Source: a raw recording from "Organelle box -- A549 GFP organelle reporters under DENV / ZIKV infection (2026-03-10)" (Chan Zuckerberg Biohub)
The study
Live A549 human lung adenocarcinoma cells, each well carrying one GFP-tagged organelle marker (NPM1, H2BC21, ACTB, SLC3A2 or G3BP1), were imaged in 3D every 6 h on a spinning-disk confocal in two uninfected wells, one Dengue-virus well and one Zika-virus well.

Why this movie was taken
It is one of 31 uninfected control fields with this marker (wells A4 and B4; this one is A4), for comparison with 16 Dengue and 16 Zika fields. No virus was added here. Left: GFP-tagged SLC3A2, a plasma membrane marker, as a maximum projection that may not span the cells' whole depth; gamma 0.7, fixed contrast, brightest parts can saturate. Right: label-free phase reconstructed from brightfield, one plane. Scale 0.353 µm per pixel. Four frames at 0, 6, 12 and 18 h after the first frame; filming began a few hours after virus was added to the infected wells. Cells can move, divide or detach unseen between frames. There is no correction for bleaching, drift or focus. Fields of one well may overlap. The field was not chosen for what it shows and may be uneventful.

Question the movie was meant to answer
Without virus, what do cell number, shape, position and the SLC3A2 signal look like over 18 h, as a baseline for the infected wells?

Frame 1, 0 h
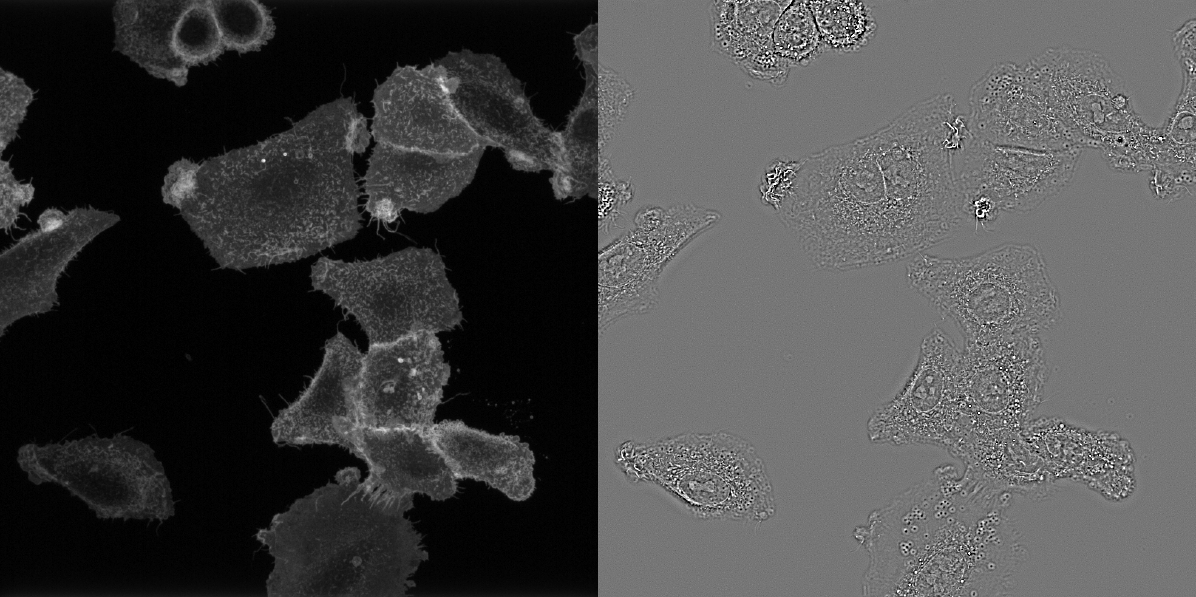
These A549 cells are an epithelial-derived lung cancer line that spreads, crawls and divides on the substrate. SLC3A2 (CD98 heavy chain) crosses the plasma membrane once. In other work it pairs with light chains such as LAT1 to carry amino acids, and it binds β-integrins, linking nutrient uptake to adhesion. It is made in the ER, delivered to the surface and recycled through endosomes, so its GFP tag reports both cell outline and membrane traffic. With no virus here, the series tests how much these features change through ordinary growth and migration.

The cells are sparse, with open substrate around small groups, and most are well spread. SLC3A2 marks short, curved surface projections, probably microvilli or small ridges, and fine filopodia or retraction fibres at free edges. It is brighter where neighbours touch, probably because two membranes lie together or stand upright there. Compact, ruffled knobs at some margins probably hold folded membrane. A few internal spots and rings suggest endosomes, while specks beside the lower cluster may be shed membrane.

Two adjoining cells at the upper edge are rounded and optically dense, so they may be dividing, freshly divided or weakly attached. The large spread cell appears to contain two nuclei in phase, and the lowest cell is dim and rich in vesicles.

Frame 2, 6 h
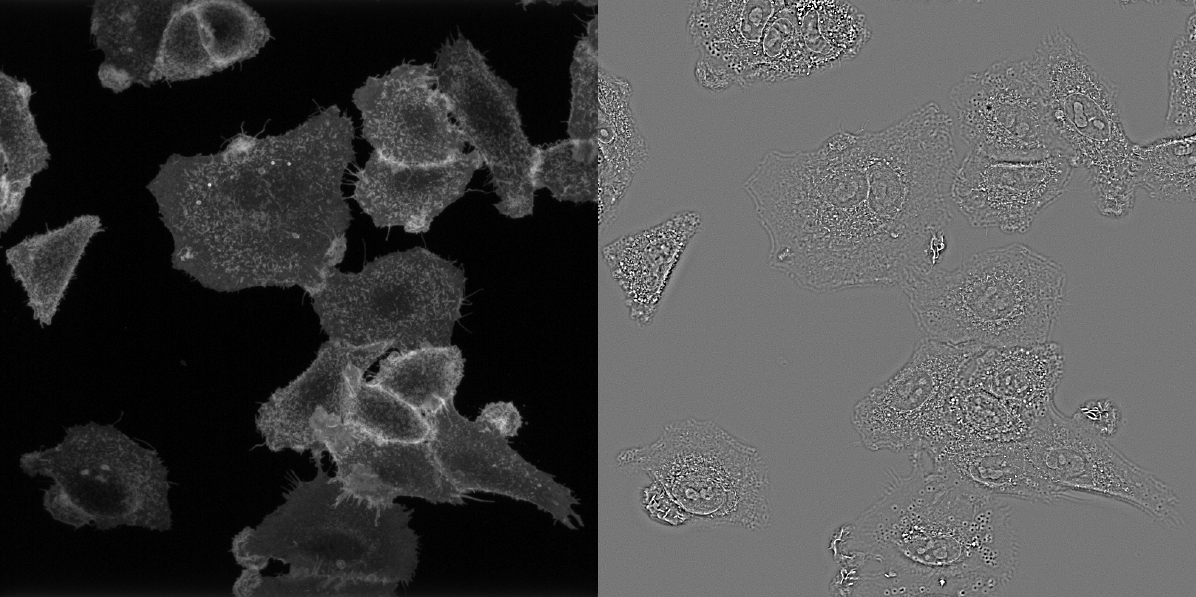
The cells are still growing and spreading over open substrate, raising their cover of the field from about 36% to 43%, and one has probably divided. In the central cluster, the single cell with bright internal spots has given way to two adjoining cells, each about half its size, with strong SLC3A2 outlines. Cytokinesis followed by partial respreading fits this well and 6 h is ample time, though mitosis went unseen and a neighbour could have moved in.

The rounded pair at the upper edge has flattened onto the substrate and shares a bright, straighter contact. Recent daughters regaining adhesion would look like this, as would any loosely attached pair settling. The compact, blebby cell at the lower right of the cluster has also spread into a long process, and its typical SLC3A2 signal falls by about a third. At the left edge a dense triangular cell stands where a larger, flatter one crossed the edge; if it is the same cell, it has retracted and grown almost twice as bright. Both cases suggest that brightness follows membrane folding and cell height as well as SLC3A2 amount.

The large cell keeps two nuclei and has spread further, reaching the cell below it. Its ruffled knobs have moved or been replaced, so they are probably transient folds. Below the dim, vesicle-rich lowest cell, the edge of a second dim cell is now in view.

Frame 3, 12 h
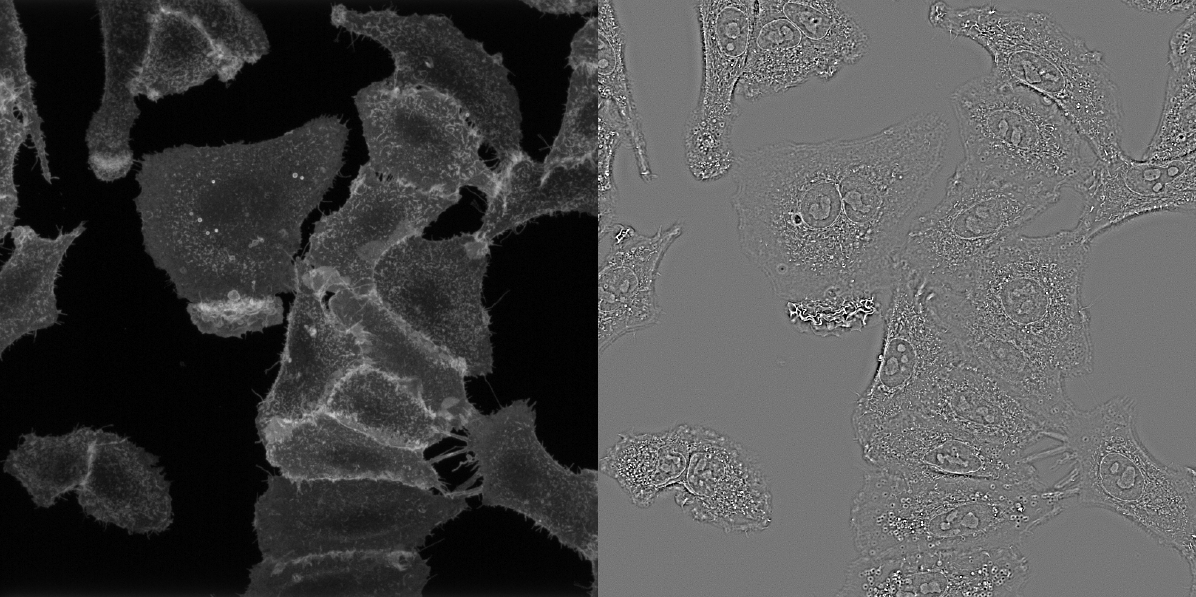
The cells are crawling, spreading and rearranging, so that they now cover about 54% of the field, and another has probably divided: the isolated cell at the lower left is replaced by two small adjoining cells with an SLC3A2-rich contact. Their paired nuclei near that contact suggest sisters, though mitosis fell between frames and a neighbour could have arrived. The pair together covers about a fifth more area than the single cell did and carries about half as much SLC3A2 signal again, so the membrane gained by this likely lineage is not simply a diluted share of the old.

The large binucleate cell has lost its bridge to the cell below, whose nucleus has shifted about 11 µm away, and now abuts a different cluster cell. It piles folded membrane behind a broad, ruffled lower margin, probably through actin-driven protrusion. The short projections over its body have become sparser, while its bright SLC3A2 spots and rings have risen from about five to eight; some may be macropinosomes or endosomes. In the central cluster, the likely daughters have nearly doubled in area and their bright outlines have softened by roughly a fifth to a quarter, supporting the link between brightness and cell height. Uniform bright patches at junctions probably mark overlapping lamellae.

The right-hand cell has pulled away, leaving taut retraction fibres that still tether it to the cluster. At the upper edge, the flat cell beside the former rounded pair extends a long process with a bright tip. At the left edge a broad, flat cell again crosses the border, probably the triangular cell respread.

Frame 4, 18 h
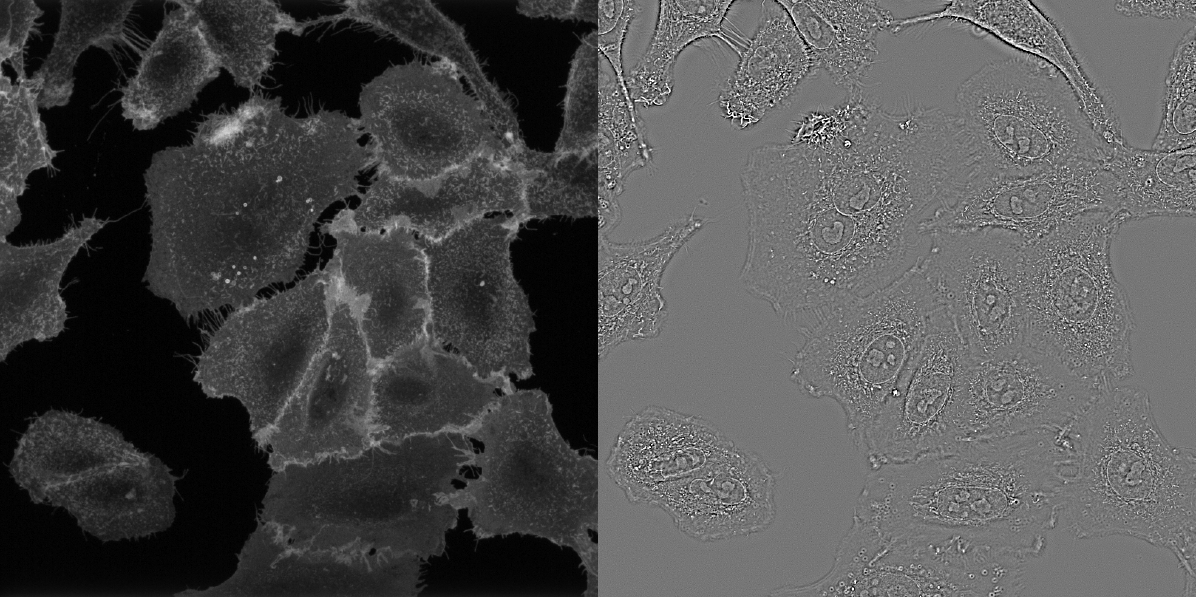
The cells are crawling, spreading and repacking, now over about 64% of the field, with no division evident: the central cluster has about as many nuclei as before and no cell is rounded for mitosis. Its cells now meet along narrower, straighter SLC3A2-rich borders, probably as overlapping lamellae withdraw and adhesion and cortical tension balance, though bright overlap patches persist at some corners. The right-hand cell has spread back against the cluster and lost most of its long tethers, so that separation was temporary.

The large binucleate cell has lost its lower ruffle and piles folded membrane at its opposite edge, probably because local Rac-driven actin assembly shifted sides. Its two nuclei have swung by about 50°, fine fibres now link its lower flank to a neighbour, and its internal rings and spots persist. The isolated pair stays attached as its contact turns oblique, and it has gained about a quarter more area and a third more SLC3A2 signal.

Above, one cell has thinned into a taut spindle. The cell with the bright-tipped process has drawn its tip back but keeps a shorter one with a ruffled end, and retraction fibres now tether it to the former rounded pair, one of which has itself formed a ruffled front. Without added virus, 18 h therefore brings large shape and position changes, likely divisions and nearly twice the initial cover, but no general loss of SLC3A2 signal (typical level over the cells within about 5% of the start) and no obvious cell death.

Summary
SLC3A2 carries its GFP tag through the surface and endosomal membranes of these A549 cells. It therefore reports outline, folding, contacts and some internal traffic. Actin-driven protrusion, retraction and adhesion probably power the shape changes.

At 0 h, small groups of spread cells lay on open substrate, with one closely apposed rounded pair. By 6 h that pair had flattened along a shared junction, as young daughters or resettling cells would. Two compact cells had also replaced one in the central cluster, probably by division. By 12 h, the isolated cell had become two adjoining cells, another likely division. The right-hand cell had pulled away on retraction fibres, while the likely daughters in the cluster had nearly doubled in area and their outlines had softened. By 18 h, the right-hand cell had rejoined its neighbours and the cluster had packed along sharper SLC3A2-rich borders. The large binucleate cell kept both nuclei while membrane folds appeared at successive parts of its margin. Throughout, cells filled the open substrate, though mitosis itself was never caught.

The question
The movie answers this partly. Without virus, cells stay attached and spread, and their cover rises from about 36% to 64% of the field. Visible cells, including partial ones at the edges, rise only from about 18 to 23 or 24, so each covers more ground on average. The 0–6 h and 6–12 h pairs support two likely divisions; later additions at the edges may be migration. Shape and position change greatly between every frame, including retraction and temporary separation from neighbours. SLC3A2 stays at the surface, brightest at contacts, folds and compact cells, and its typical level over the cells holds within about 5%. In the isolated lineage, projected signal rises about 2.6-fold as area doubles, so at least there new surface seems to be supplied with new SLC3A2. Three other uninfected fields, one from this well and two from B4, also gain cover (41–45% to 61–70%) with no fall in signal, though both B4 fields are brighter. Exact counts and division rate remain uncertain, because cells cross the edges, the interval is 6 h, and bleaching and focus are uncorrected.

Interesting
1. *Moving membrane folds.* The binucleate cell carries folds at its sides at 0 h, below at 12 h and above at 18 h, while its bright SLC3A2 spots rise from about two to eight or more. In other cells, ruffles close into macropinosomes (PMC8355319). The changed fold positions are clear; the link to uptake is a guess. Image every minute with fluorescent dextran and an actin marker, with and without the macropinocytosis inhibitor EIPA.

2. *Stable binucleation.* Two nuclei persist for 18 h and their axis turns by about 50° between 12 and 18 h. Failed cytokinesis or fusion could explain this, and the cell may be arrested. Binucleation is fairly certain, arrest is not. Use longer lineage imaging with a nuclear marker and FUCCI, plus p53/p21 staining.

3. *Dim cells at the bottom.* The vesicle-rich lowest cell is dim at 0 h, and a second dim, vesicle-rich cell lies below it from 6 h on, at first only as an edge. They may be sisters inheriting low SLC3A2, unrelated cells as one moves into view, or simply flatter cells. Confidence is low. Track lineages and compare volume-integrated GFP with surface CD98 antibody.

